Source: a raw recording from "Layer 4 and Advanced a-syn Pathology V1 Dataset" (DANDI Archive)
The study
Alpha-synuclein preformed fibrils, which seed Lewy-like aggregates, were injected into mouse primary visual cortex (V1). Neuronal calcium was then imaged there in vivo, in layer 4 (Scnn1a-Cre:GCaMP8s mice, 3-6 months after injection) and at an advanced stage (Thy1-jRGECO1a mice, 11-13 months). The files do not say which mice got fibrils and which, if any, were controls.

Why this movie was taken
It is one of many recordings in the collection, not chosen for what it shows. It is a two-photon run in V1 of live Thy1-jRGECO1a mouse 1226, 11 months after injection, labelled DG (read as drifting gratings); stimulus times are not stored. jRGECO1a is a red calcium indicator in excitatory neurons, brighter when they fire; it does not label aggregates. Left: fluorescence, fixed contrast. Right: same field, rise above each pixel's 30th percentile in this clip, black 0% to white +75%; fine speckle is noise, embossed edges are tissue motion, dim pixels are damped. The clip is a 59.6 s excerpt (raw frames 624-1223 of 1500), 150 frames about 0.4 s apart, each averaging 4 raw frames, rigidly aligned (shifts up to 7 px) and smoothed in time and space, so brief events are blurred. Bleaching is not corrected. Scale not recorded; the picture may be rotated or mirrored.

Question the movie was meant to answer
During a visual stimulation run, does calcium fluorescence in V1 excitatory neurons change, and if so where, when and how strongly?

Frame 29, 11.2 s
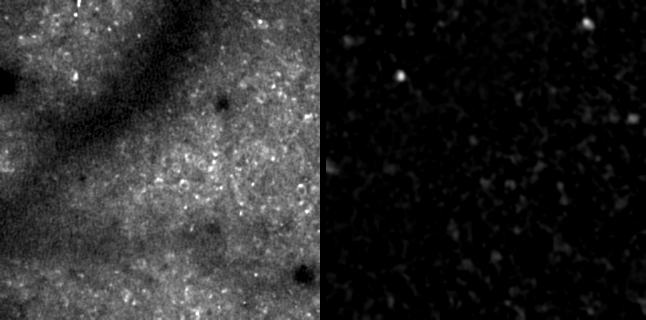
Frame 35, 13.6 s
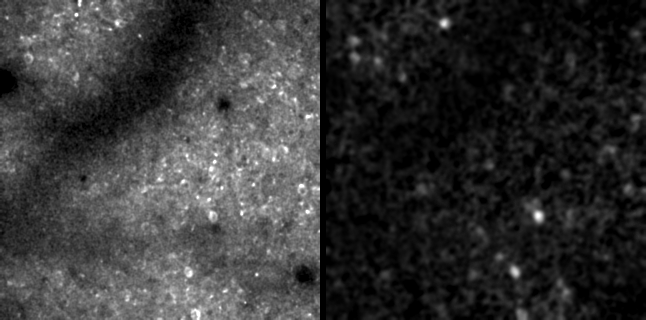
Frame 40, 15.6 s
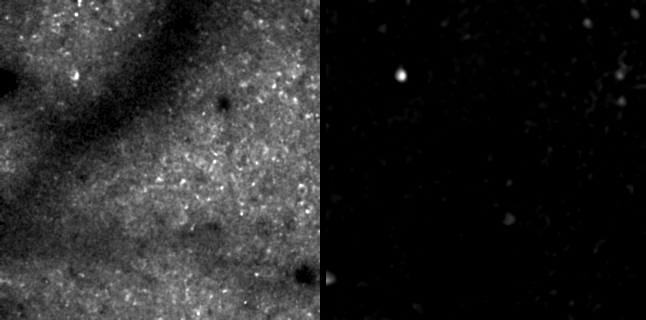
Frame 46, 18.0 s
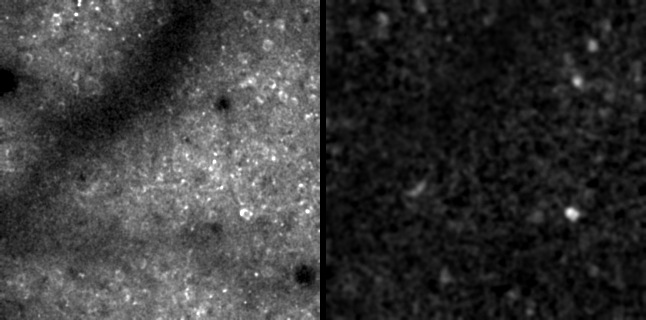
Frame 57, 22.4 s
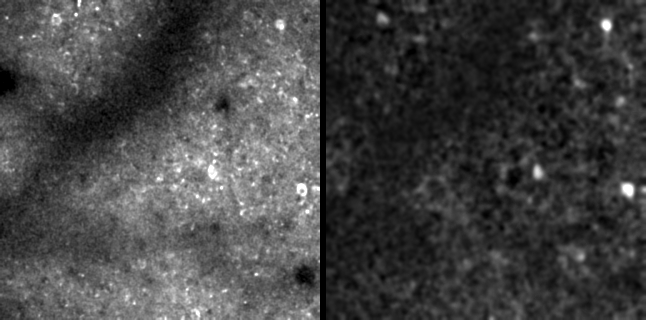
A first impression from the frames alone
A neuron active in neuropil troughs seems to answer two of every three cycles. Frames: bouts near 11.2-12.8, 15.2-16.0, 27.2-28.0, 34.8-36.0 and 39.2-40.4 s fall as the haze drops or sits low, and a very faint spot appears at this site at 23.6 s. They sort into two series spaced about 12 s: ~12, 23.6 (faint) and 35.6 s; and 15.6, 27.6 and 39.6 s. Slots near 19.6 and 31.6 s look empty. The anatomy is fixed throughout. Inference: it may be tuned to the offset or late phase of particular gratings, to the blank between them, or fire on release from inhibition. A pure rebound neuron should answer every trough, so selective skipping favours stimulus tuning plus a phase preference.

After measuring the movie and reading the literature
One neuron flares as its surroundings dim
In one minute of mouse visual cortex imaging, one neuron flared five times, each time as the overall brightness of the field fell within a roughly 4-second rhythm, which may be a response late in, or after, certain visual patterns, but it did not reliably follow a two-in-three rule.

The test that matters, aligning this cell to grating onset, offset and direction, cannot be run: stimulus times are not stored. What follows is one cell of 193 and five events.

Most of this cortex brightens and dims together, with a 4.02 s rhythm. The same period appears in another run of this mouse (3.98 s) and in mouse 1166 (4.00 s). It is missing from the spontaneous run, but also from mouse 1218, which carries the same label. I infer that 4 s is the stimulus cycle. Strong grating-driven neuropil modulation is known.

The crescent-shaped soma beyond the vessel flares at 12.4, 15.6, 27.6, 35.6 and 39.6 s, by 52 to 91% before any correction, with clipped pixels. All five bouts start at one phase of the cycle (R = 0.987; p = 0.0002, about 0.005 allowing for 27 cells), while the distant field is falling. Its raw trace is the only one of 193 to correlate negatively with the field (-0.49).

Several measurements weaken this. The fourth bout starts with the field still high, and the local surround is not low at its peak, so only four of five bouts peak in a local trough (p = 0.09). A chance search over the 21 strong cells gives such an antiphase cell 4% of the time, and over all 193 cells 41%. Nine of 13 clear field troughs go unanswered or nearly so. Another cell shares its phase, with four events, without being anticorrelated.

Artefact is unlikely. The raw intensity rises as the surround falls, so subtraction did not create the sign. Neighbouring structure stays in place, and field dips scale with baseline. Frame averaging blurs onsets but cannot produce this.

The first reader's rule is not established. Two of every three cycles fits 7 of 8 slots between 12 and 40 s (p = 0.14), or 8 of 8 only by counting a faint bump; over the clip it fits 10 of 14. The cell is silent at the 44-56 s slots. Focus may contribute near 44 s, but structure recovers by 49-55 s. The short excerpt can make such patterns.

A late-phase or offset response to some stimuli is the best reading, at 50%. Chance or state-driven bursting (22%) and a late-phase ON cell (17%) remain open; inhibition was not measured. No comparable cell appears in five other movies, where this soma was not re-imaged. Delayed selective grating responses and OFF neurons in mouse V1 are in print. This would be one more case, and it says nothing about alpha-synuclein.

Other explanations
1. Chance or state-driven (running, pupil) bursting of a sparse cell. 22%. For: five events, irregular skipping, silence after 41 s, a cell picked for looking odd, family-wise p = 0.41 over all cells and 0.042 over the 21 strong ones. Against: onset phase p = 0.0002, about 0.005 after allowing for 27 cells.
2. A grating-tuned ON cell with a late preferred phase or displaced receptive field, or one driven by the next stimulus. 17%. For: fixed phase; phase-locked cells in this field have varied phases, and cell 8 shares A's. Against: 15 of 22 cells with 4 s power are within 0 to +0.5 s of the field phase.
3. Release from inhibition or rebound. 8%. For: rises as the field falls. Against: 9 of 13 troughs unanswered or faint. Not testable with this sensor.
4. Artefact. 3%. Over-subtraction is excluded by the raw trace. Left-field structure correlation with A and B masked is 0.87 to 0.88 at bouts, 0.91 in a quiet period; residual shifts are at most 0.5 px. Whole-frame template correlation was modestly related to A (r = 0.36) and the left-field value, not masked for A, dips at bouts, as A's own brightening would cause. Field dips scale with baseline (slope about -0.13, r about -0.7), against additive light leak. A focus change may contribute to silence at 42-46 s (0.76), but structure recovers to 0.89 by 49-55 s.
PROCESSING: the movie is a single plane, not a projection. Averaging 4 frames and 1-2-1 smoothing blur onsets by roughly 0.4-0.8 s and could not make one soma rise as its surround falls. The 59.6 s excerpt (600 of 1500 frames) can create an apparent two-of-three pattern.

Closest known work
Nearest: PMC4537103 (Funayama 2015; passages read): mouse V1 L2/3 neurons show an orientation-selective late response hundreds of ms after a brief grating flash, lasting about 2 s. Same: delayed, stimulus-selective V1 activity. Differs: short flash, early response too, stimulus times known. Left as new: only one more possible example, in an alpha-synuclein study mouse of unknown treatment.
PMC9072422 (passages read): ON and OFF neurons are abundant in mouse V1 (895 OFF, 379 ON in one dataset). Differs: ON/OFF receptive fields, not grating offset.
PMC5519560 (passages read): V1 neuropil is strongly and coherently modulated by drifting gratings. Same: field-wide rhythm. Differs: no antiphase soma in the passages read.
PMC6557841 (passages read): 'soloist' V1 neurons; uncoupled rather than anticorrelated.
PMC6181368 (passages read): Thy1-jRGECO1a grating responses; no V1 offset cells in the passages read.
PMC8643497 (passages read): fibrils raise activity and synchrony in S1; different effect.
PMC10849505 (passages read): responses in learned grating sequences with grey gaps; needs training.
PMC12369306 (abstract only): optogenetic rebound in V1.

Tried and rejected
Neuropil over-subtraction: rejected, the effect is in the unsubtracted trace. Motion or focus: small at the bouts. Additive light leak: dips are roughly proportional to baseline.
A 12 s stimulus sequence: field autocorrelation is 0.47 at 12 s against 0.23 at 4 s, but the population pattern does not repeat at lag 3 slots (-0.06 and 0.08; -0.29 with slow drift removed). Drift removal biases short lags negative in every movie and no lag gave a clear repeat anywhere, so this test is weak. The other two rhythmic runs show no extra 12 s peak.
My own first wording, that all five bouts are in troughs: narrowed after a check, since bout 4 has no local trough and starts with the field high.
Neighbour B at 75,89 is a separate cell with different bouts. The first multi-movie script stopped at the spontaneous run because no cell passed threshold; rerun with a lower threshold.

